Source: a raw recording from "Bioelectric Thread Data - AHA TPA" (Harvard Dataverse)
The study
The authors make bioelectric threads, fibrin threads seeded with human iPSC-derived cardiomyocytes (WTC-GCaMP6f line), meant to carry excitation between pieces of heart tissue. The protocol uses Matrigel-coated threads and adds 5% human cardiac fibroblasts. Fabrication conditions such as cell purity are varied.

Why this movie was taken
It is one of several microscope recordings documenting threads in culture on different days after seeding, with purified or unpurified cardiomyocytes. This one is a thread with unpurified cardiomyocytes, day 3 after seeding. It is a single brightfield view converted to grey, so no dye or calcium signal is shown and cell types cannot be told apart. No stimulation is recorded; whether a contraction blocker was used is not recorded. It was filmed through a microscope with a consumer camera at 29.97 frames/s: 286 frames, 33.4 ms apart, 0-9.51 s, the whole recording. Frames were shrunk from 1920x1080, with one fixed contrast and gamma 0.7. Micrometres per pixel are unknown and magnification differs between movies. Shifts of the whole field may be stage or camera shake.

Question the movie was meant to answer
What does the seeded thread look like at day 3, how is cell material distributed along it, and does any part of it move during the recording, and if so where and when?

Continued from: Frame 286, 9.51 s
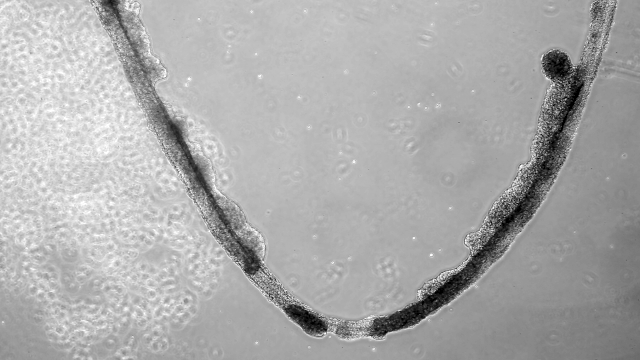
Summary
Human iPSC-derived cardiomyocytes and accompanying non-muscle cells have formed uneven tissue on a compliant fibrin thread, and the loop is moved by what is most likely a spontaneous beat. The recording opens with a swing that fits the relaxation of an earlier beat. It slows into creep and has nearly stopped by about 1.9 s. Pulls then begin near 2.8, 5.85 and 8.95 s, about 3.1 s apart (19 to 20 per minute); a slow drift from about 8.7 s leads into the third.

In each pull, the aggregate and upper thickly coated arm edge inward, then the thinner-coated arm moves outward, by about three tenths of the thread's width, and the bend lifts by about half as much; the aggregate then reverses. The pull peaks after about 0.25–0.3 s. The return starts nearly as fast, then creeps until the thread almost rests; the third return is cut off at 9.51 s. The resting position is not fixed: from the first pause to the third, the bend settles further toward the thickly coated arm by a little under a tenth of the thread's width.

Probably, pacing cells fire, calcium makes sarcomeres pull, and calcium clearance lets strained fibrin recoil. The visible thread's path shortens by only about 0.2% at each peak, and local changes are about 1% and of mixed sign, so the contracting site is unknown.

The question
The movie answers this partly. The distribution is clear in any frame: thick tissue and a rounded aggregate on one arm, thinner lobes on the other, and dense segments separated by paler stretches at the bend. It also shows clearly that the thread moves while cells on the dish stay still. The pulls run at about 2.8–3.05, 5.85–6.07 and 8.95–9.2 s, each followed by a return; the thread is close to rest at 1.87, 5.74 and 8.5 s.

The movie does not show which tissue contracts, which cells are muscle, or whether excitation crosses the pale stretches. Two full intervals support the rhythm. Unpurified threads filmed on days 1 and 5 also move repeatedly, about every 4.1 and 3.6 s, which favours beating, but without a stimulation record "spontaneous" remains an inference. The rhythm is slower than the 0.84 Hz reported for stem-cell-derived cardiomyocytes on fibrin microthreads at day 7 (PMC6004416).

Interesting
1. In all three pulls the aggregate and upper thick arm move one or two frames before the thinner-coated arm. The pull may start on or beyond the thick arm, although slack fibrin could cause the same lag, and the thinner-coated arm moves most where it leaves the view, so muscle outside the view may matter. Confidence is low to moderate. Faster imaging of GCaMP6f along the thread, before and after cutting it, would test this.

2. Dense segments at the bend end abruptly at paler stretches and keep their spacing to within about half a percent through each beat. Cells may have compacted into separate clumps, or seeding may have been patchy; the gaps could block conduction. The pattern is clear, its cause and effect uncertain. Imaging from day 0, staining for troponin, vimentin and connexin 43, and pacing one side of a gap would help.

3. The return has a quick phase and a slow tail, and the tail carries the loop slightly past its previous resting place. This could be viscoelastic recoil and drag, yielding of the fibrin, or lingering muscle tension. The shape is well supported, the cause is not. Comparing calcium with displacement, and releasing a stretched thread under a contraction blocker, would separate these.

